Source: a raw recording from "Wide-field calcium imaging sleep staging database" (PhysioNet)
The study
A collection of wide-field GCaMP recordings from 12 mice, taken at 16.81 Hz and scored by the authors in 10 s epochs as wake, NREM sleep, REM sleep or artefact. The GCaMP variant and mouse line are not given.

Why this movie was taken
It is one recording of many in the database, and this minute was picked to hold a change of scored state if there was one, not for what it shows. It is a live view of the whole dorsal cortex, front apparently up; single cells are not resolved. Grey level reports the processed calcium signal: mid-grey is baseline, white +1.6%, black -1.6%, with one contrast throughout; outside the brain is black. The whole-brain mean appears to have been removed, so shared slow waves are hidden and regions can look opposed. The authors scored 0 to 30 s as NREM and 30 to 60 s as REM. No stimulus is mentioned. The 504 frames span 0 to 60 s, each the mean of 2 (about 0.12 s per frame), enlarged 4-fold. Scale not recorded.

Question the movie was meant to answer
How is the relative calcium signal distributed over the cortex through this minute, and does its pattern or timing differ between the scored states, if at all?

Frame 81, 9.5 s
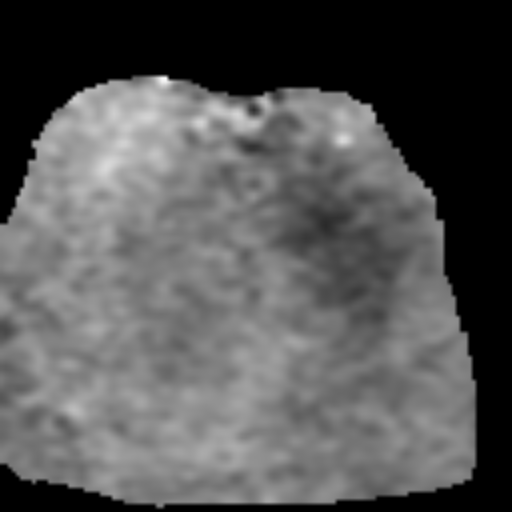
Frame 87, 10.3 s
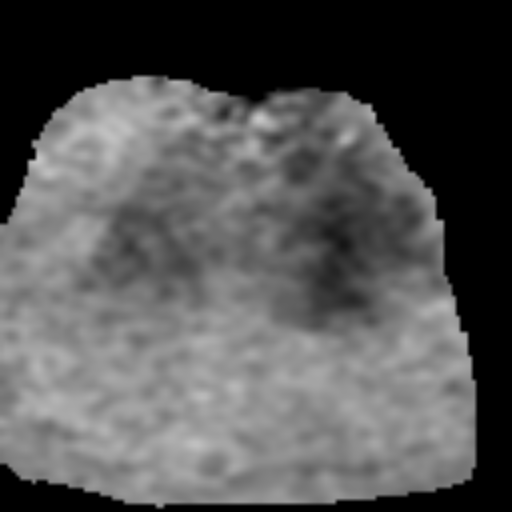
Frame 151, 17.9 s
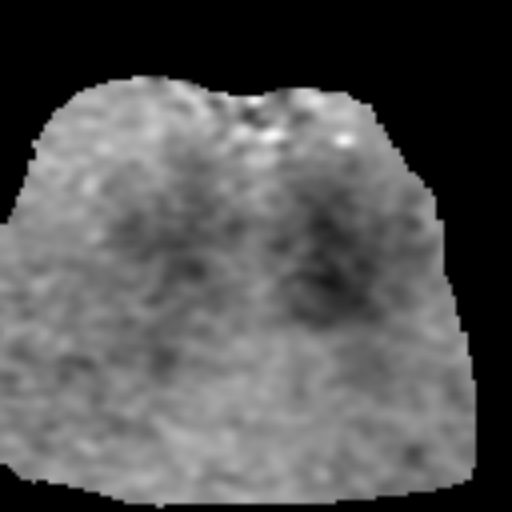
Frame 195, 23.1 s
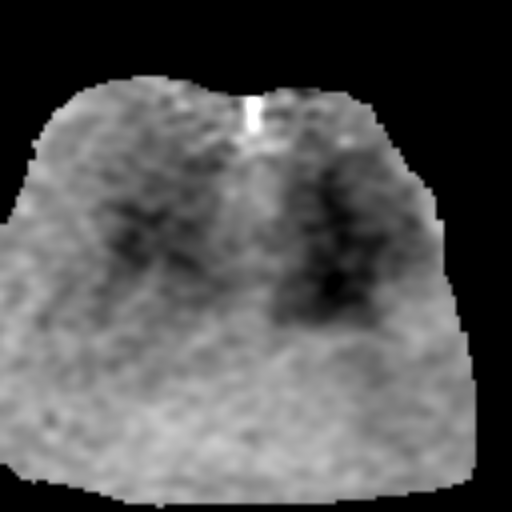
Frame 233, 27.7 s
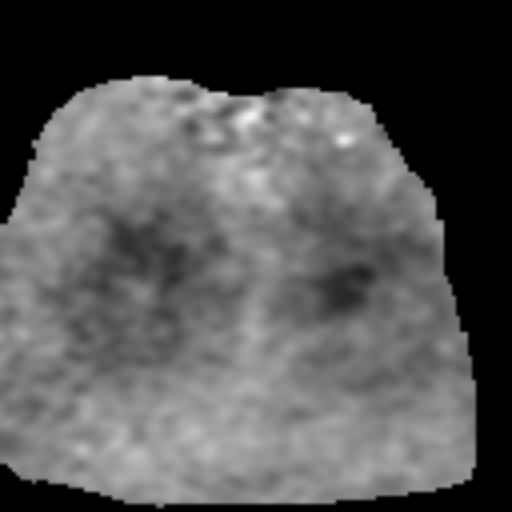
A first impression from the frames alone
The left quiet zone is built from two recurring foci whose balance changes. Seen: in the close-ups the left trough repeatedly resolves into the same two dark foci at nearly fixed sites, in scored NREM (5.1, 13.6, 15.4, 23.1, 25.6, 27.3 s) and scored REM (30.8, 31.5, 32.4, 34.1, 46.0, 46.2, 48.7 s). Sometimes one dominates: the medial one at 0.0, 3.3 and 33.9 s, the lateral one at 39.1 and 47.8 s. The notes treat the left trough as one territory. Inference: the foci may be two body-map modules, perhaps forelimb and hindlimb cortex, that share a slow quiet phase but are gated separately. A surface vessel between them could also split one trough optically.

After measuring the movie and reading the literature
Left quiet zone has two fixed dark spots
In one sleeping mouse, the relatively quiet patch of left sensorimotor cortex has two dark spots at fixed places whose balance drifts slowly, and most of that drift follows a wider side-to-middle gradient around them, so separately controlled body-map areas are not shown.

The decisive tests of the body-map idea, an atlas or limb-stimulation map, a vessel image and many sleep bouts, cannot be run on these data. What can be settled is whether the two foci exist and how their balance behaves.

The foci exist. In this minute the left sensorimotor quiet zone has minima at the same two sites in NREM and REM, 12.6 native pixels apart, with brighter tissue between them in 94-97% of frames. Their balance drifts slowly. Four of the five named moments of dominance hold; at 47.7 s the two are equal within 0.05%. The lateral site is clipped at black around 31-33 and 45-47 s.

The drift is largely not private to the foci. Tissue at least 8 pixels away, compared from lateral to medial, predicts 62% of the balance in held-out blocks, and 57-81% in three other recordings of this mouse. Pairs of ordinary neighbouring sites give about equally repeatable maps in the other hemisphere, and a map that readily finds the border with posterior cortex finds none between the foci here, though two of three other recordings show a moderate one. Still, about 40% of the balance is unexplained, and the two traces are not one trace at two gains.

The gap between the foci is partly a stable local texture: in 8 of 12 recording-and-frequency tests the midpoint responds clearly less than both sites. But this notch is missing in the slow band of both recordings that pass from NREM to REM, so a fixed optical gain is not a sufficient account. Vessel-like lines run nearby but not visibly through the gap. Vessel, tissue and module causes all remain untested.

One result favours modules: the lateral site deepens more than the medial in REM in both NREM-REM recordings of this mouse. In one of them this belongs to a broad left-sided pattern. Two other mice show no clean pair.

Could processing have made it? Removing a frame-wide mean can darken or lighten the whole trough but cannot place two foci or change their difference (inference); the minute is an excerpt, so state comparisons rest on one transition per movie. The authors' smoothing blurs the pair rather than creating it, and other per-pixel corrections could leave a static offset (inference).

The record is silent and its paper was not found. Quiet sensorimotor cortex in REM is published (PMC9653484). What is left is a modest detail in one hemisphere of one mouse.

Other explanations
1. Two body-map modules, perhaps forelimb and hindlimb, with partly separate control. About 25%; not excluded, since adjoining modules would also make a gradient. The required tests (atlas, limb stimulation, many bouts) cannot be run. For: stable sites; L leans to right anterolateral and M to right posteromedial cortex, clearest in fc5 and fc2 (L-M maps correlate 0.94 on the right; 0.84 with another band); right-hemisphere traces predict L-M (cross-validated 0.26 main, 0.49, 0.59, 0.39); L deepens more than M from NREM to REM in 2 of 2 Ms2 NREM-REM movies (-0.77 to -1.11 against -0.76 to -0.97; -0.64 to -1.08 against -0.54 to -0.64). Against: in fc9 this belongs to a broad left lateral-frontal pattern; control pairs equally repeatable; NREM-to-REM agreement of the L-M map only 0.21, against 0.7 for shifted pairs; no main-movie boundary between foci.

2. A surface vessel splitting one trough. About 15%. For: notch recurs; vessel-like curves pass posterior to M (fc5) and anterior to the foci (fc2). Against: none visible through the midpoint; no slow-band notch in main or fc9. Undecided: residual-noise maps are poorly reproducible (0.27-0.36) and there is no raw fluorescence image.

3. Noise or processing alone. About 5%. Fixed positions and recurrence argue against noise.

4. Display saturation. Cannot make the foci in unclipped frames; weakens balance claims near 31-33 and 45-47 s.

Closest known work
Nearest: PMC9653484 (opened by passages). Cortex-wide GCaMP6s in sleeping mice: REM has high occipital/retrosplenial and low sensorimotor activity, NREM alternates between REM-like and opposing patterns, and upper- and lower-limb cortex are separate atlas regions. Same: the quiet sensorimotor territory deepening into REM. Different: the passages read describe no two-focus substructure or limb-to-limb balance; figures not seen. Left as new: only the two-site texture and its drift, in one hemisphere of one mouse.

PMC7026117 (opened by passages): voltage-dye imaging with forelimb, hindlimb and whisker templates; spontaneous activity contains limb-specific motifs. Same: limb areas can have separable spontaneous events. Different: depolarisations under isoflurane or in quiet waking, identified by stimulation, not sleep troughs.

PMC6284571 (opened by passages): commentary on GCaMP resting connectivity that treats large-vessel signal as physiological noise; background for the vessel rival only.

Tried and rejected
My earlier reading of a gain notch fixed across all states and bands was too strong: with a reference trace that excludes the foci it is clear in 8 of 12 tests and absent in the slow band of main and fc9. Noise-based vessel maps: contaminated by real fast activity or poorly reproducible. Seed-difference maps suggested two bilateral networks in fc5 and fc2, but control pairs did about as well in most comparisons; L-M was highest for fc5-fc2 (0.84 against 0.34-0.78). The step in network preference moved with line position and state when re-tested. Other mice: no clean left pair. One search was refused for budget.

